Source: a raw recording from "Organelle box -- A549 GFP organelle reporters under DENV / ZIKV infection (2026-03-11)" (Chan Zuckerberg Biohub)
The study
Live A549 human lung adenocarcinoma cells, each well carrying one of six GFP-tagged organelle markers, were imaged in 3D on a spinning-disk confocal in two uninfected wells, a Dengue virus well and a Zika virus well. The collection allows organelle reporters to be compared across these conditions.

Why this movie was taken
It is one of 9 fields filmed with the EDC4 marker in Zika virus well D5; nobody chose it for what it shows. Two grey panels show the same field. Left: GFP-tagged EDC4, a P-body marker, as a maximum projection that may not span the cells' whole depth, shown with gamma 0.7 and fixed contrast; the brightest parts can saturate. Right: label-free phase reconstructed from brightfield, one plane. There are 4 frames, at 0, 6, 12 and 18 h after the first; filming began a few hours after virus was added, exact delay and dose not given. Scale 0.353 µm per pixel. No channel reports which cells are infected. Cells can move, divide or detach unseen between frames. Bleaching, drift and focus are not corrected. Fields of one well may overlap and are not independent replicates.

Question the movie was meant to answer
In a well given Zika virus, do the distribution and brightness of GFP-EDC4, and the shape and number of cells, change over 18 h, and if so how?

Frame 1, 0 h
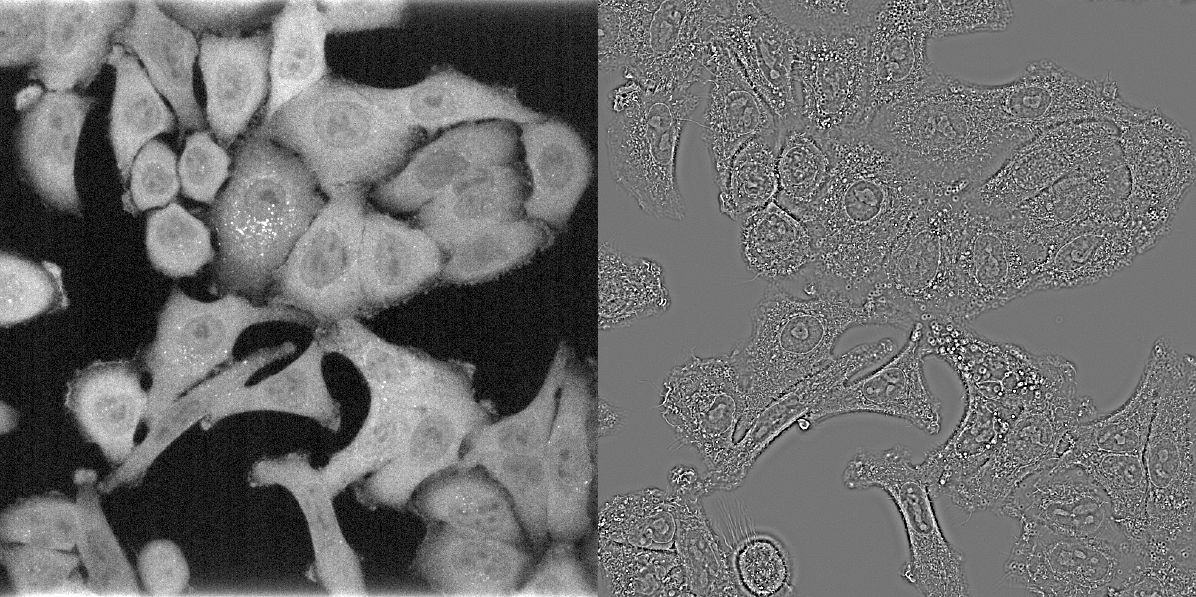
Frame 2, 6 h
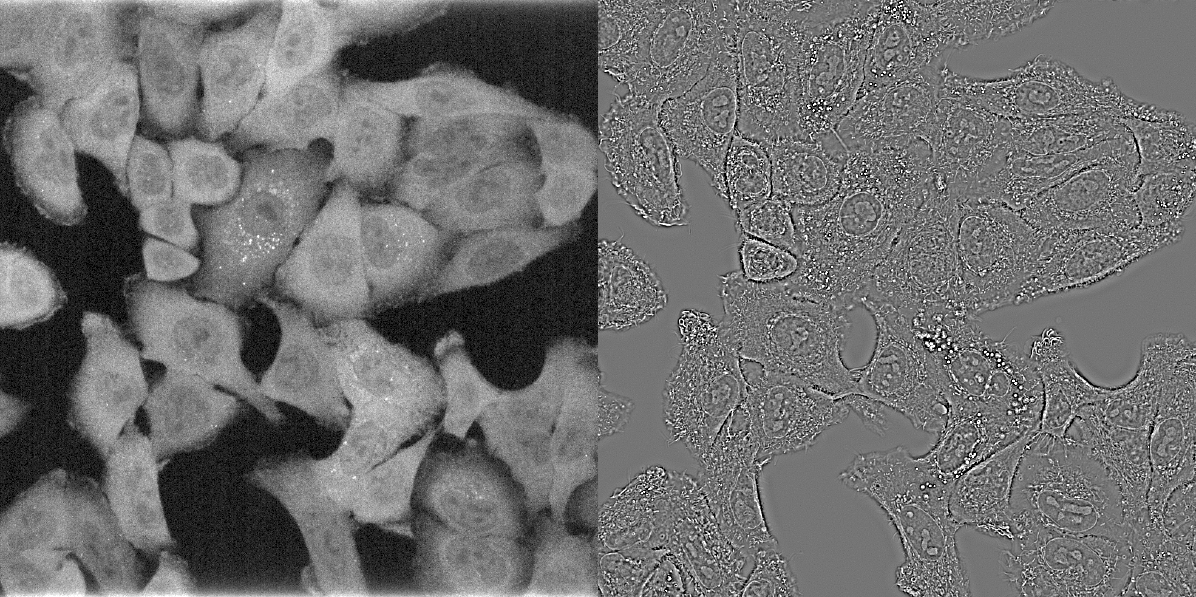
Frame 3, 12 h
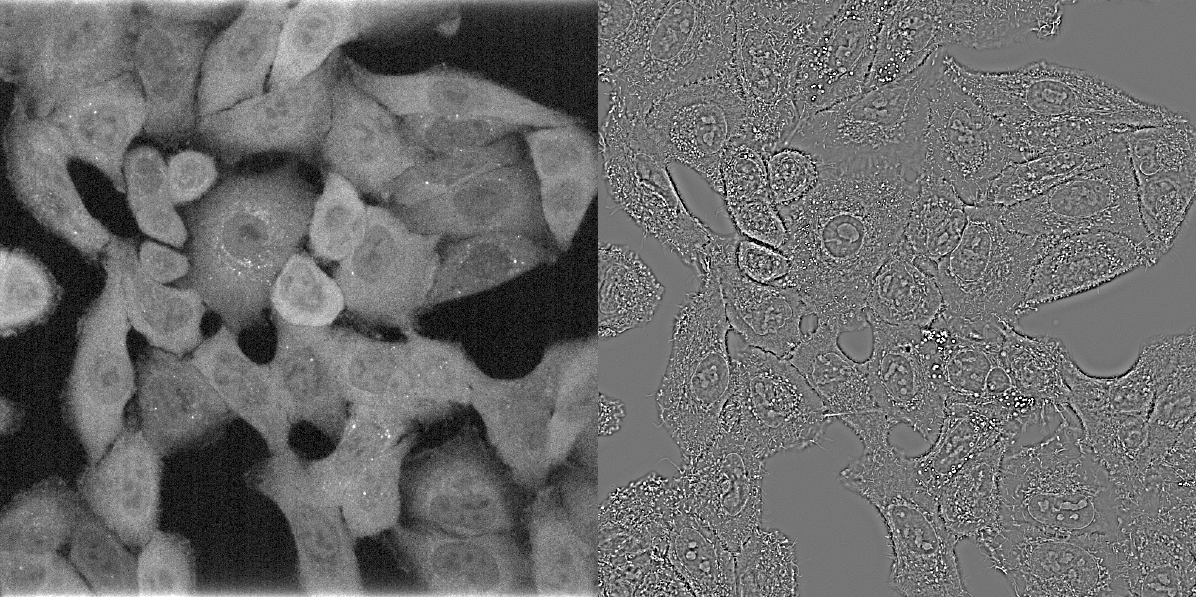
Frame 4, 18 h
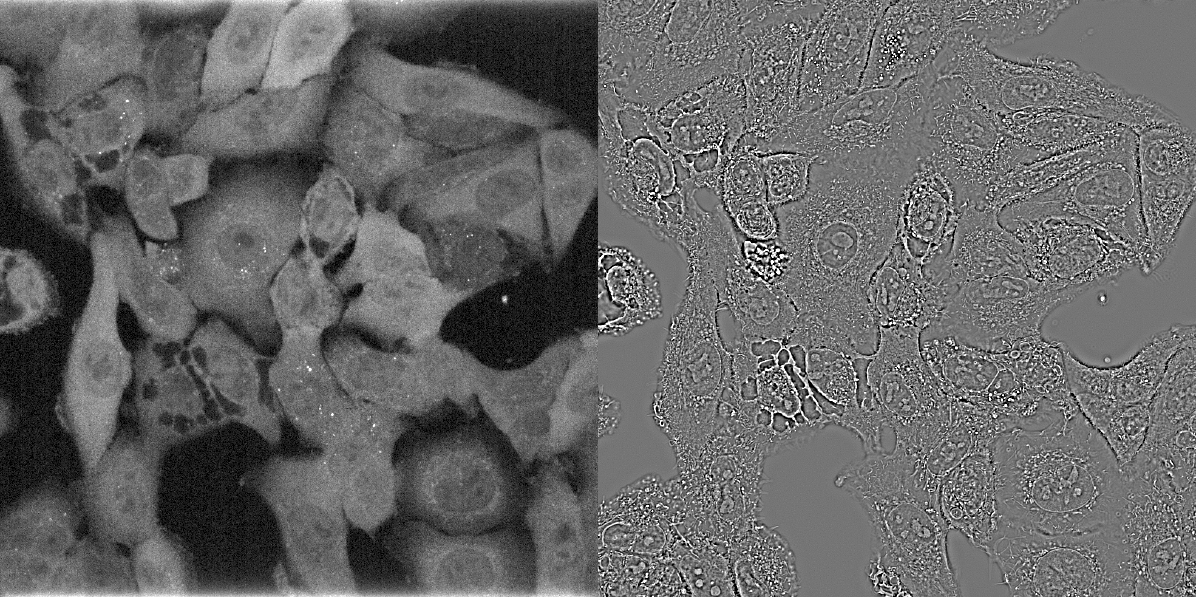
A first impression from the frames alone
Large EDC4-excluding vacuoles appear within one 6 h interval in several separated cells. At 12 h no cell has clear EDC4-free lumens. At 18 h several separate cells have smooth, large ones with sharp phase borders, while most neighbours have none. Swollen-ER vacuolation and paraptosis-like death are known from other Zika-infected cells, so a late viral effect is a strong candidate. Near-synchrony in cells that do not touch suggests infection by the initial inoculum or a shared delayed stress rather than spread alone. Infection and vacuole origin are not shown here.

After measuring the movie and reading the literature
Large vacuoles appear in Zika-well lung cells
In one well of human lung cells given Zika virus, six cells in this field fill with large fluid-like bubbles between 12 and 18 hours of filming while most neighbours do not, which resembles the swollen-compartment damage already known from Zika infection, although nothing in the movie shows which cells are infected.

What cannot be tested comes first: no antigen, organelle marker, z-stack or second Zika well exists here, and three automated detectors failed to show more vacuoles in Zika than in control fields because they could not separate vacuoles from gaps and nucleoli. The comparison between wells is by eye and not blinded.

The first reader's observation holds for this field. Six cells, of roughly 40 by eye, look ordinary at 12 h and contain large, smooth-edged lumens at 18 h, dark in GFP-EDC4 and sharply rimmed in phase. Focus shift or bleaching would not give matching boundaries in two channels in selected cells only.

Could the projection have made them? A maximum projection hides rather than creates dark lumens, but it cannot tell a lumen from a gap by shape, and several lie along a former contact between two cells. With gamma undone, eleven lumens read 15-24, their surroundings 58-97, and gaps 4-6, like bare background, which suggests cytoplasm above or below the lumens. Against this, one upper-left place was already dark at 12 h (25.8), and one place chosen as a gap in ZIKV_0 reads 26.6. Lumens in an isolated cell and around nuclei in ZIKV_6 support an intracellular site; single border lumens stay uncertain. 'EDC4-excluding' should read 'strongly depleted'.

About three cells at 18 h show the change in each of the other two Zika fields opened, and 0 of 3 non-Zika fields show a clear case, with one ambiguous Dengue cell. All Zika fields share one well.

Appearance within one interval is true of this field only: 1 spindle cell in ZIKV_0 has lumens at 12 h and the matching cell has none at 18 h. With 6 h sampling, near-synchrony cannot tell infection by the initial inoculum from shared stress.

The best explanation is a late Zika cytopathic effect in a subset of cells (about 0.7), with non-viral stress of this well the main rival (about 0.2). Infection, origin and later death are inferred; ER, endosomal or macropinosome origin is open.

The record has no paper. The phenomenon is known: opened papers describe vacuolation in Zika-infected myoblasts and neural progenitors and ER-derived vacuoles in review, citing Monel et al. 2017, which I could not open. Zika in A549 changes cell shape from about 24 h after infection. My searches found no open paper showing these vacuoles in live A549 cells, which would in any case be an ordinary extension.

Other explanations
1) Well-specific, non-viral stress (medium, inoculum, osmotic or imaging stress) in D5, about 0.2. For: a single Zika well. Against: a minority of cells are affected beside normal neighbours; no clear case in one field each of A5, B5 and C5.

2) Spaces between cells, about 0.05 for the whole set, higher for single lumens along the border of the pair and of the upper-left cells. For: some lie along the former contact line; one was dark at 12 h; one ZIKV_0 comparison gap reads as bright as a lumen. Against: main-field lumens 15-24 against gaps 4-6; lumens also in the isolated left-edge cell and around nuclei in ZIKV_6.

3) Ordinary vacuolation of dying A549 cells, about 0.05. Against: no clear case in controls, but only three fields.

As an origin under any cause: macropinosome or endolysosome swelling (methuosis-like, described in A549, abstract of PMC9267113), about 0.3, not excluded. Cell-in-cell engulfment, below 0.05: a round body inside a shell in some cells, but single cells occupy those places one frame earlier.

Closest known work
Nearest opened: PMC7508361 (passages): Zika-infected human myoblasts, strong vacuolisation at 48 h by EM, caspase-independent; its introduction says massive vacuolisation characterises the effect in most cell lines. Same: vacuoles after Zika. Differs: myoblasts, fixed, infection controlled. Left over here: the appearance in living A549 cells at 6 h steps, without proof of infection.

PMC9555206 (passages): neural progenitors, 217 of 247 infected cells (88%) vacuole-positive; infected cells identified.

PMC6971992 (passages): review, ER-derived vacuoles leading to paraptosis-like death.

PMC9431523 (passages): Zika in A549, shape change from about 24 hpi; word search returned no passage on vacuoles.

PMC7381349 (passages): organelle reorganisation in Zika infection; no passage on vacuoles or P-bodies returned.

PMC7697661 (abstract only, not opened): vacuoles by EM in infected neural progenitors.

Monel et al. 2017 EMBO J (PMC5470047): tried, not in the open collection. Known here only through papers citing it: ER-derived vacuoles by time-lapse and EM; HeLa, fibroblasts and astrocytes. It is probably the closest of all.

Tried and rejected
GFP-only hole detector: at 18 h 13, 13 and 10 hits in Zika fields but 21 and 11 in uninfected and 20 in Dengue; it picks up nucleoli and gaps. GFP hole plus phase rim: too permissive, and the printout was cut off before the controls. Stricter rim-sector detector: at 18 h with threshold 0.5, 4, 3, 6 (Zika) against 2, 3 (uninfected) and 5 (Dengue); with 0.6, 3, 2, 1 against 0, 1 and 0. It missed most obvious vacuoles, and of 14 shuffled hits about 5 were real vacuoles, so neither count is used. Phase contrast (SD) rises over time in all six fields, so it is not specific. Fixed-position readings gave lumens 20.6-52.7, and of seven places meant as gaps three read 8.6-16.2 and four 36-101, having landed on cells or edges; replaced by local minima, a choice that favours low values in both lumens and gaps.

